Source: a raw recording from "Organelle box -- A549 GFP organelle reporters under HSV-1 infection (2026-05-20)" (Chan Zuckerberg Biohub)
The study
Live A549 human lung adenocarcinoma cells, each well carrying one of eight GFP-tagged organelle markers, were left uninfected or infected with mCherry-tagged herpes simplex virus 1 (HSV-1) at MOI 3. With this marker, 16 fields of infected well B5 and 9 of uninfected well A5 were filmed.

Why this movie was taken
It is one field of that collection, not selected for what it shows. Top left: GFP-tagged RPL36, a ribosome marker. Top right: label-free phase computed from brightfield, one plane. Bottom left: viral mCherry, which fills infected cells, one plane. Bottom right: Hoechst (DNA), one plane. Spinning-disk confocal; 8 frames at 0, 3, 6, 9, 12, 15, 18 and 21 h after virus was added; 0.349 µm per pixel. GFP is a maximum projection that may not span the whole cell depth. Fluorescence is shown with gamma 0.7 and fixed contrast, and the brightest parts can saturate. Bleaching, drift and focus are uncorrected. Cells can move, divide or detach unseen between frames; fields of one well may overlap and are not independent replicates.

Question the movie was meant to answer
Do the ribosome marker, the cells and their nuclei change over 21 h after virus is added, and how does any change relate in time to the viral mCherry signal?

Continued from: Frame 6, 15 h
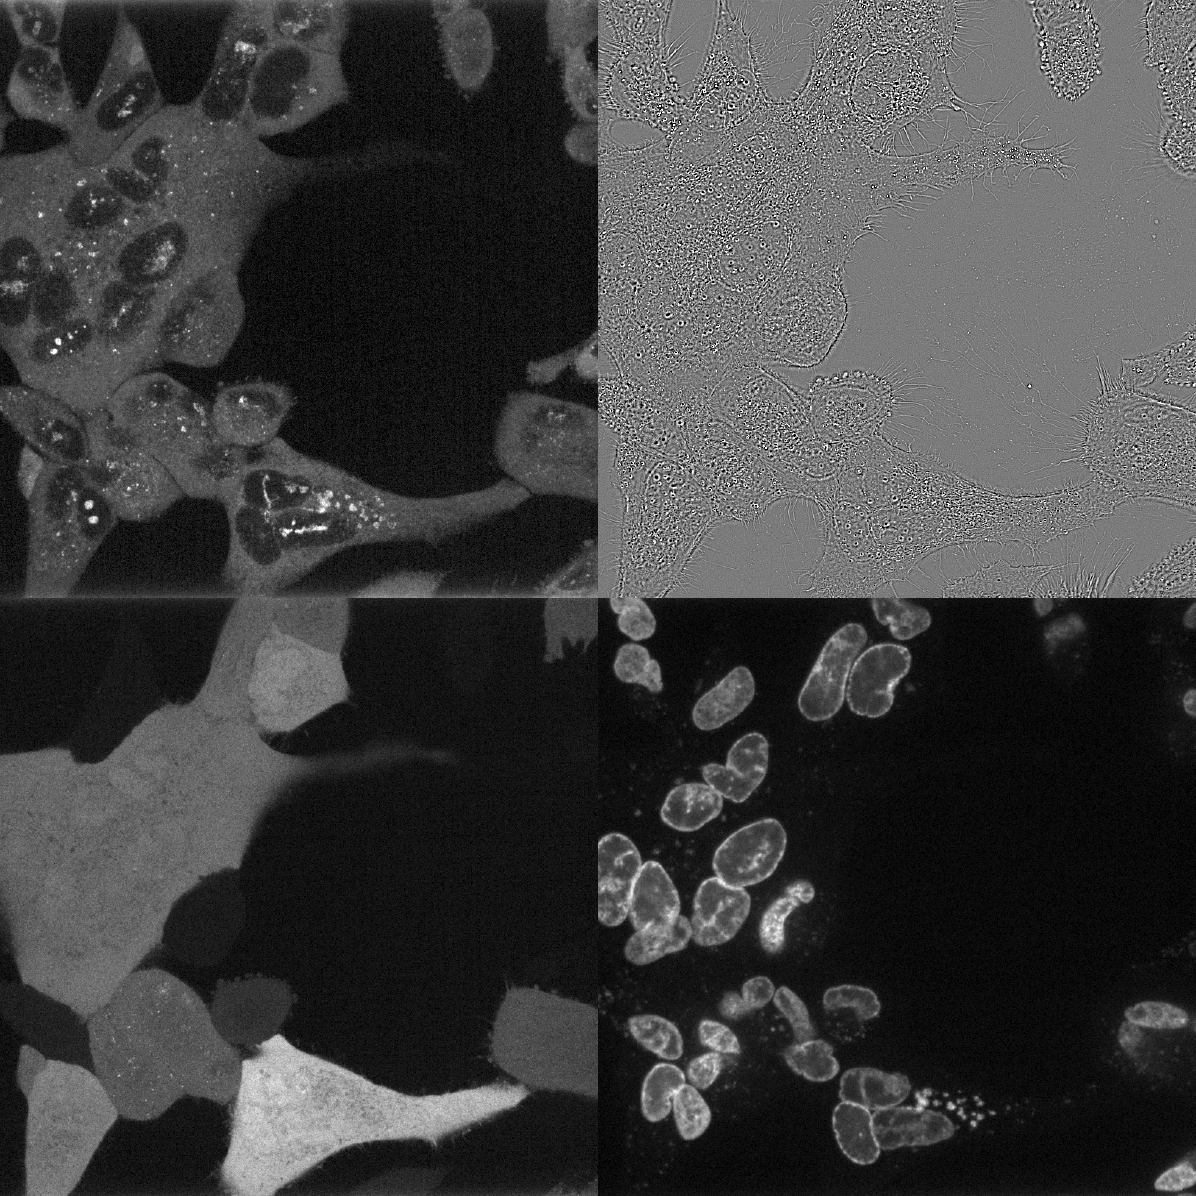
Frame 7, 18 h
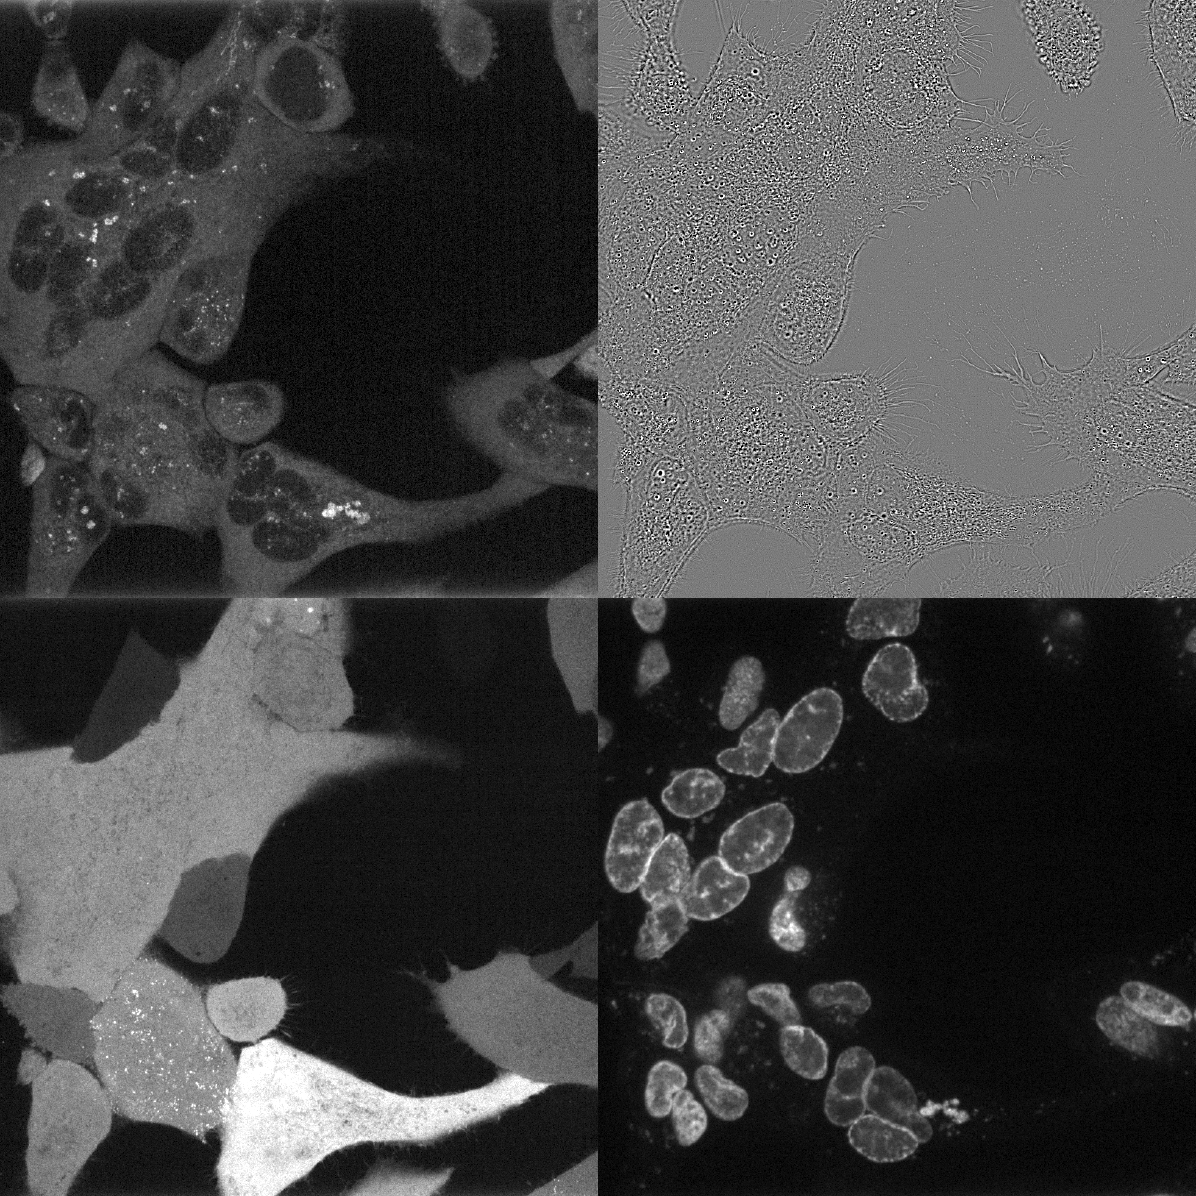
Viral expression is now visible in nearly every cell of the cluster, and nucleoli are losing their RPL36. In the syncytium the diffuse patches have faded to faint specks inside dark, chromatin-rimmed nuclei. The three-nucleus cell has reduced its strands to small remnants; in the two nuclei that held them, nucleoli failed only after the shared mCherry was already high. Large-subunit assembly has probably collapsed there. Cytoplasmic RPL36 is about a quarter below its 0 h level, against no change to roughly 15% less in uninfected fields. Some ribosome loss is therefore possible, but a cell with little or no mCherry is dimmer too, and cell thickness also affects the signal.

The nucleus of the cell absorbed from above now lies within the shared body, strengthening the fusion reading, and the syncytial nuclei are drawing closer, many now touching. The abnormal-nucleus cell and a small rounded one remain separate but have brightened about fourfold, the latter losing its blebs; each probably expresses viral genes itself. The upper cell that showed mCherry first has instead stopped brightening, and the syncytium has overtaken it, so its reporter production has probably levelled off. mCherry specks have multiplied in the oval syncytium, perhaps as degradative vesicles or viral assemblies. The cell across the gap has extended toward it, so motility survives infection.

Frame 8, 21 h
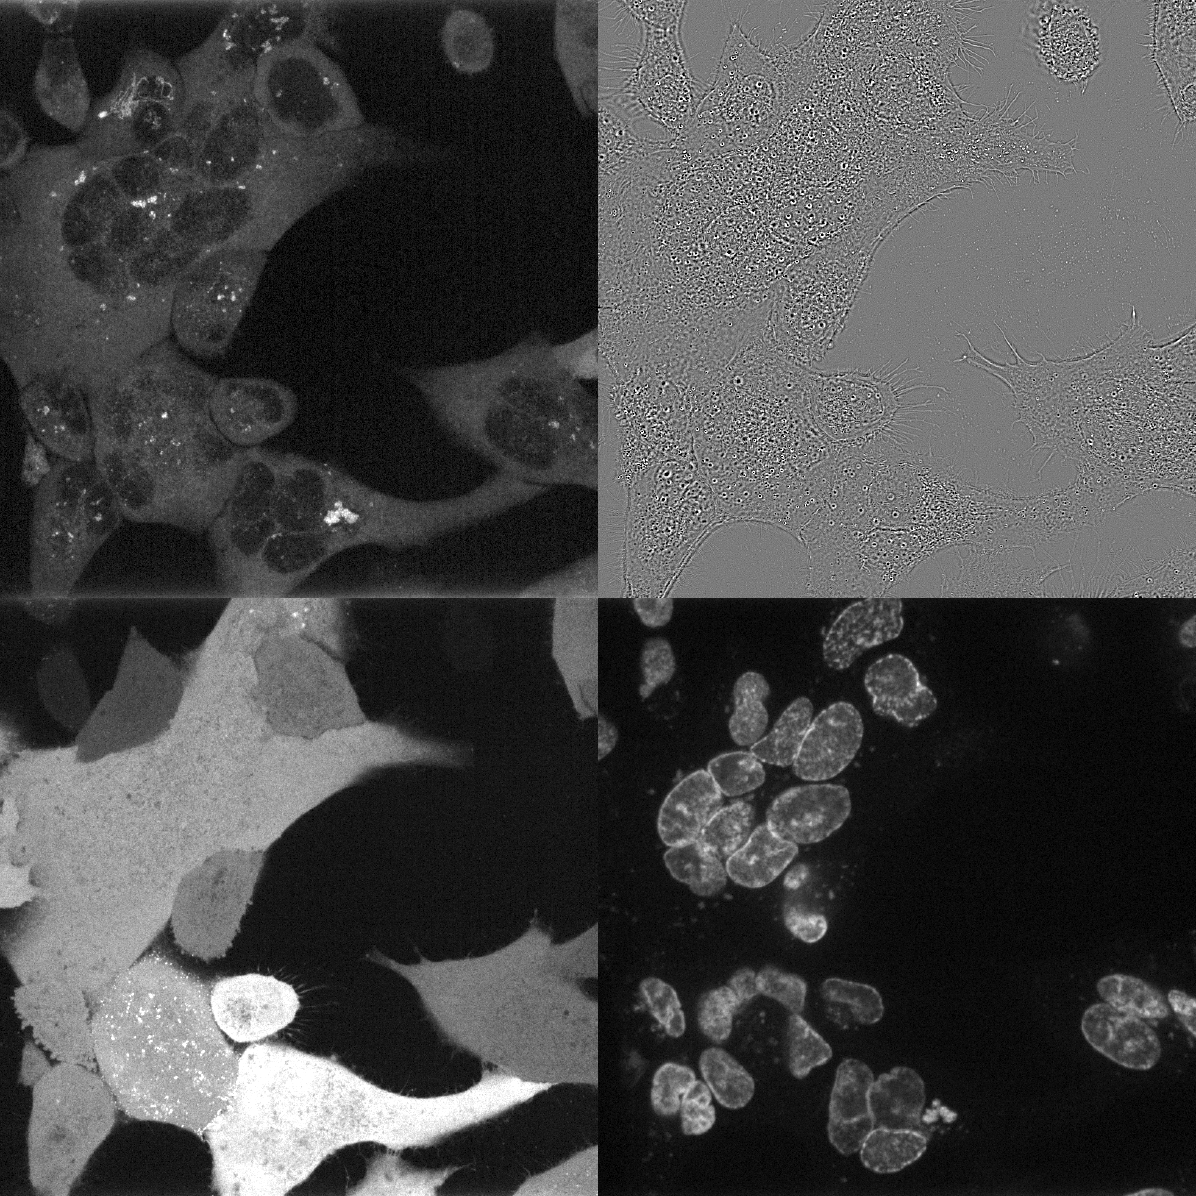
The syncytium is organising its shared interior: its nuclei, already gathering at 18 h, have packed into one tight cluster with bright RPL36 puncta among them. Eight nuclei that spanned about 110 µm at 15 h now span about 65 µm. Microtubule motors probably draw them together, though contraction could contribute. Chromatin rims persist and nucleoli remain reduced to specks, so nucleolar assembly shows no recovery.

Fusion probably continues across the gap, where the mCherry border with a dimmer neighbour has vanished. Part of that neighbour keeps brighter RPL36, so mixing may be incomplete, or it may have raised its own expression. The small rounded cell stays separate yet has brightened further, and the abnormal-nucleus cell has about doubled, its DNA now in two clearly separated bodies. A previously negative cell at the upper left is faintly positive, so infection remains asynchronous.

In a weakly positive cell nearby, RPL36 has gathered into bright threads around or over the nucleus, of uncertain identity. Overall, retraction and nucleolar compaction preceded mCherry. Severe nucleolar loss usually followed it, but in the abnormal-nucleus cell fading came first. Cytoplasmic RPL36 persists, though about a third dimmer than at 0 h, and most cells of the cluster remain attached.

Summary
RPL36 joins large ribosomal subunits in nucleoli before export, so it marks both ribosome assembly and the cytoplasmic pool. From 0 to 3 h the cells spread and closed gaps, with bright nucleoli and dark nucleoplasm. By 6 h they were retracting and their nucleoli were more compact, before any visible mCherry; open space then grew from 13% of the field to about 42% at 12 h, while uninfected sheets kept closing. Faint mCherry appeared at 9 h together with hollow, chromatin-rimmed nuclei, probably because viral replication compartments displaced host DNA. Fusion had probably begun by then: a faint, evenly filled body already held several nuclei. By 12 h at least five nuclei shared one bright body, and further cells joined by 15 h, probably through viral fusion proteins on cell surfaces. Nucleolar RPL36 became irregular strands, then diffuse patches at 15 h and specks or remnants by 18-21 h, suggesting that subunit assembly had largely failed. Cytoplasmic RPL36 fell by about a third but persisted. By 21 h the syncytial nuclei had packed together while mCherry kept rising in most cells. Most of the cluster stayed attached, and infection was still asynchronous.

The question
Largely yes. Nuclei, nucleoli and cell shape all change in the infected well and not in the uninfected fields checked, whose cells reached 94-99% cover with intact nucleoli at 21 h. Retraction and nucleolar compaction precede visible mCherry (6 h). Nucleoli had lost about a quarter of their share of the nucleus, against under a tenth without virus. Chromatin rims first appear alongside faint mCherry (9 h) and become widespread by 12-15 h. Severe nucleolar RPL36 loss generally follows the reporter (15-21 h), but the order varies: two nuclei of the three-nucleus cell keep bright strands at high mCherry, while the abnormal-nucleus cell loses its nucleolar signal around 12-15 h with mCherry absent or barely detectable. Cytoplasmic RPL36 falls 32% by 21 h, against a 17% fall to a 3% rise in three uninfected fields. Bleaching alone is therefore an unlikely explanation, though cell thickness and focus are not excluded. Three-hour sampling, cell fusion and one well per condition limit attribution; mCherry onset also does not date viral entry.

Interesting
1. Syncytial nuclei draw together: eight nuclei spanning about 110 µm at 15 h span about 85 µm at 18 h and 65 µm at 21 h, with RPL36 puncta among them. Part of this is a late-fusing nucleus moving in. Microtubule motors may gather them around merged centrosomes. The clustering is clear, the mechanism a guess. Label microtubules and centrosomes, and inhibit dynein or depolymerise microtubules after fusion.

2. In the three-nucleus cell, RPL36 blobs coincide with Hoechst granules at 15 h and form one clump by 21 h. Similar Hoechst granules existed at 0 h and in uninfected cells, so they are not necessarily viral. Lysosomes taking up ribosomes are possible, but bleed-through or autofluorescence is not excluded. Test with LAMP1, LC3, unlabelled controls and autophagy inhibition.

3. Reporter brightness predicts nucleolar state poorly. At 12 h the three-nucleus cell, newly fused from cells that included at least two without visible mCherry, has one rimmed nucleus nearly empty of RPL36 beside two with bright nucleoli. Fusion probably hands mCherry to nuclei at an earlier stage of infection. I am fairly confident of the mismatch and the fusion, less that infection stage explains it. Label ICP8, nascent rRNA and nucleolin, and compare fusion-defective virus with frequent imaging.

